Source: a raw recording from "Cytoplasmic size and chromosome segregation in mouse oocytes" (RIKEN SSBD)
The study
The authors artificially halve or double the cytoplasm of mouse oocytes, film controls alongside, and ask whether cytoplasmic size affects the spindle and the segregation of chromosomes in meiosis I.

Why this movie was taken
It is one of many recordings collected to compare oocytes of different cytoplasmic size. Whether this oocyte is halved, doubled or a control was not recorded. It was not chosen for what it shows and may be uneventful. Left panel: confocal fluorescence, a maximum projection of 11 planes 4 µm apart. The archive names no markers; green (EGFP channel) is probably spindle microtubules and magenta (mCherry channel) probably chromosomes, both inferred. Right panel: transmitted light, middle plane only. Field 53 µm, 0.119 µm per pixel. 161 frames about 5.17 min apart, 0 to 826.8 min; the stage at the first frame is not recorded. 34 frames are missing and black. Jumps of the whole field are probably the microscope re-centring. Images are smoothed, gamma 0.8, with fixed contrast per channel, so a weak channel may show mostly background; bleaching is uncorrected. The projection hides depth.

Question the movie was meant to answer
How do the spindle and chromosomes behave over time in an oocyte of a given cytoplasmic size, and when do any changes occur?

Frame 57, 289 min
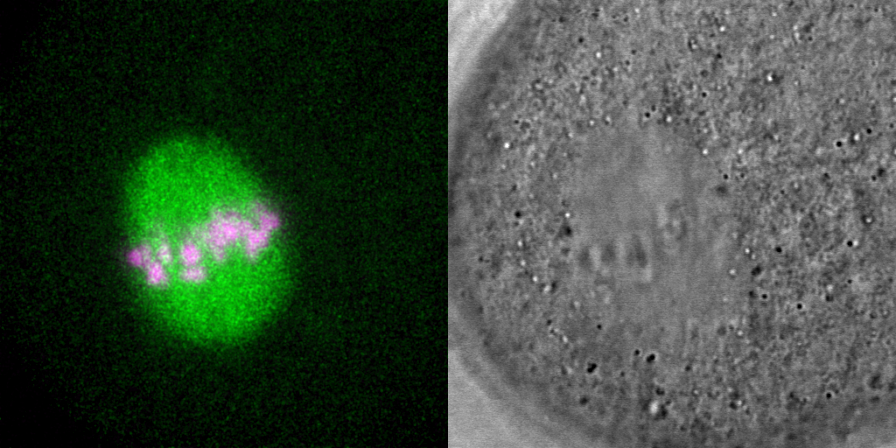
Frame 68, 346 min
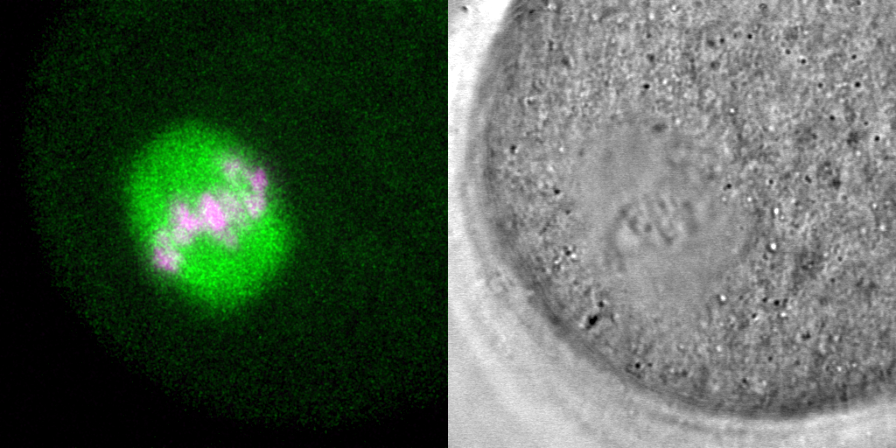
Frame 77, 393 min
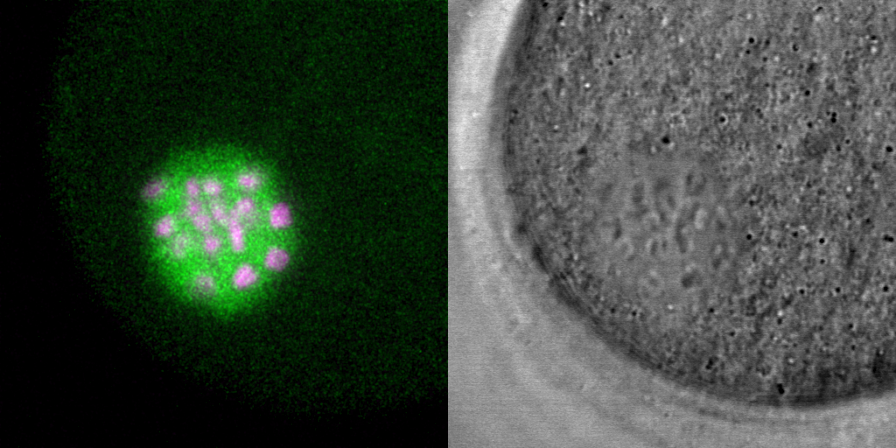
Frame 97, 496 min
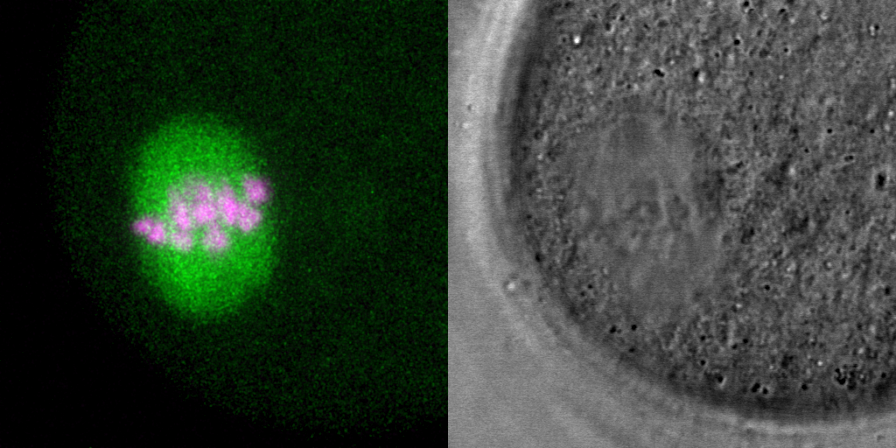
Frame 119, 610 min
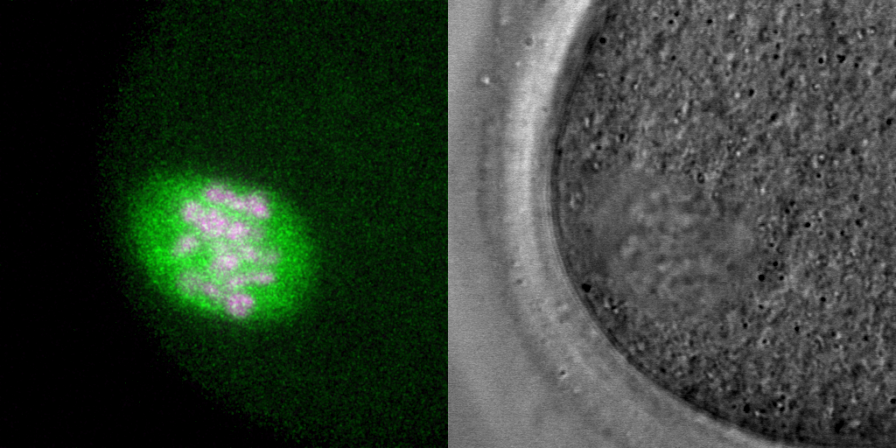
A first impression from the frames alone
The spindle tumbles repeatedly, with similar episodes about 4 h apart. Seen: the axis leans about the same way at 346, 563 and 801–827 min. The first two leans are followed by a rounded, near end-on view (393 and about 615–636 min) and a return to side view (about 470 and 700 min). The recording ends during the third lean. From 543 min the projected axis keeps turning in one sense, through half a turn by 713 min and about 45° more by 827 min, while the spindle stays on the same side of the oocyte. Inference: this looks more like slow, sustained tumbling than a search that stops once a pole meets the cortex. A steady torque from cortical actin or cytoplasmic flow could drive it. The whole oocyte rolling about the line from its centre to the spindle would also keep the spindle in place, and then the brief pole-first pose would be partly a projection effect. Two full episodes and a partial third do not prove a period.

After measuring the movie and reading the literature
An undivided egg's spindle slowly turns half around
In one mouse egg cell that had still not divided about 12 hours after losing its nuclear envelope, the chromosome-separating spindle turned slowly one way by more than half a turn in the flattened image, but whether the spindle or the whole cell turned could not be tested.

Three needed tests could not be made: the 3D axis (no z-stacks), cytoplasm rotation (granules decorrelate between frames), and any perturbation of actin or flow. The claim is therefore about a projected axis in one oocyte.

A mouse meiosis I spindle normally forms near the centre, migrates to the cortex and enters anaphase. Here nuclear breakdown fell between 67 and 93 min, a bipolar spindle formed and became off-centre, and anaphase had not occurred by 827 min. All 3 sibling films divided.

From 537 to 827 min the projected axis turned from about 11° to 222°, with no backward step in 14 20-min intervals. Thresholds do not matter, and the chromosome plate turns too. The start was chosen after seeing the data: from 289 to 529 min the turns alternate in sign, and single late frames step back. More than half the turn came in 610-692 min. Projected length fell from 25 to 20 µm and recovered, an inferred 51-55° tilt, so the pose was oblique rather than end-on.

Similar episodes 4 h apart are not supported. The first leans and returns with no net projected turn; the last lean does not foreshorten.

For the late turn, a spindle parallel to the cortex and turning in a tangent plane at about 45° elevation fits projected length to 0.71 µm, against 1.41 for constant length, with azimuth shift 0°. Against this, the same 45° model is worse than constant length in the first episode (1.83 against 1.43 µm), and edge focus changed during the turn, so depth was probably not constant. True tipping remains possible.

A speck outside the oocyte edge returns to the same position, 151-155°, before and after the fast turn. That makes rolling of the coat unlikely, but the speck is near the supposed roll axis and matches poorly at 594-625 min. Swivelling of the oocyte inside its coat is not excluded. Seen: the projected turn. Inferred: 3D path and pole exchange. Untested: cause.

The half-turn is absent in 0-of-3 siblings' favour only weakly: 2 were measurable, and none remained undivided as long. The nearest paper opened says the mouse meiosis I spindle does not rotate in metaphase; spinning is known in PLK1-inhibited, activated meiosis II. Ten searches found no report of this, but the source paper could not be opened. Projection could disguise an oblique or whole-cell turn, though it could not invent reorientation. One undivided cell, one half-turn: worth checking in z-stacks, not a phenomenon.

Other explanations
1. Oocyte swivelling inside a stationary zona about the centre-to-spindle line (about 0.30). The geometry is identical. Granules cannot decide: patch matching at 5 min gives median 0.36-0.42, same as the 40-frame null 0.38-0.41. Not excluded.
2. End-over-end tumbling with one pole toward the cortex (about 0.15). The projected axis lies along the radius at 620 min (111° against about 110°), and depth changed then; the failure of the tangent model in the first episode also favours real tipping.
3. Oocyte and zona rolling together (about 0.07). An outer speck lies at 151-155° in frames matching at 0.7 or better, 470-806 min (seen). But it is only about 8° in azimuth from the supposed roll axis (about 160°), matches are poor (0.50-0.59) at 594-625 min with jumps to 162°, and that it sits on the zona is inferred. A second speck near 142-146° is matched only at about 0.5-0.6. So rolling is unlikely, not ruled out. Field or stage rotation would turn the speck in the image and is disfavoured.
4. Segmentation, black-frame or shape artefact (about 0.03). Five thresholds and the chromosome plate agree.
5. Undirected slow drift of orientation rather than a torque. Not exclusive of 1-3 and not excluded: one run in one cell, with alternating turns before 537 min. A steady torque is not supported, as the rate is very uneven. A 4 h period is not supported.

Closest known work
Nearest: PMC8077531 (opened). Its discussion states that the mouse meiosis I spindle does not undergo oscillatory movements or rotation during metaphase and migrates straight to the nearest cortex along its long axis. Same cell and stage. Left as new: one oocyte, undivided, whose projected spindle axis turns more than half a turn; an apparent exception only, since whole-cell swivelling is not excluded.
PMC8448345 (opened): metaphase II spindle parallel to the cortex; activation rotates it, and with a PLK1 inhibitor 10 of 35 spindles spin around the cell periphery. Differs: meiosis II, activated, and travelling round the edge.
PMC6168559 (opened): cites conflicting reports of parallel meiosis I spindles rotating 90° after anaphase, against pole-first migration. Differs: no anaphase here.
PMC6959240 (opened): actin-driven migration model with a rotation term; no sustained turn in the passages returned.
PMC6063951 (opened): bivalents rotate on the spindle, not the spindle itself.
PMC7125192 (opened): cortical tension; no spindle turning in the passages returned.

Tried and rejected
Granule tracking: no better than null, no positive control, so uninformative. Turn about a radius lying nearly in the image plane (5° elevation): rms 6.4 µm, rejected under the constant-size model. Sharpness against projected length after 530 min: no correlation (rho -0.11, p 0.42), though sharpness peaks at the rounded pose and again at 810 min. Circle fits before about frame 64 fail because the edge is faint; not used. Speck matches below about 0.6 often jump and were not used. Size class: radius about 31-34 µm, not enough to call halved or control.
Projection check: flattening 11 planes hides depth, sign of tilt and pole identity. It can make a turn in an oblique plane look like tumbling and vary in speed, and whole-cell swivelling look like spindle rotation. It cannot create a continuous turn with no 3D reorientation. No averaging over time was done; 34 frames are missing.

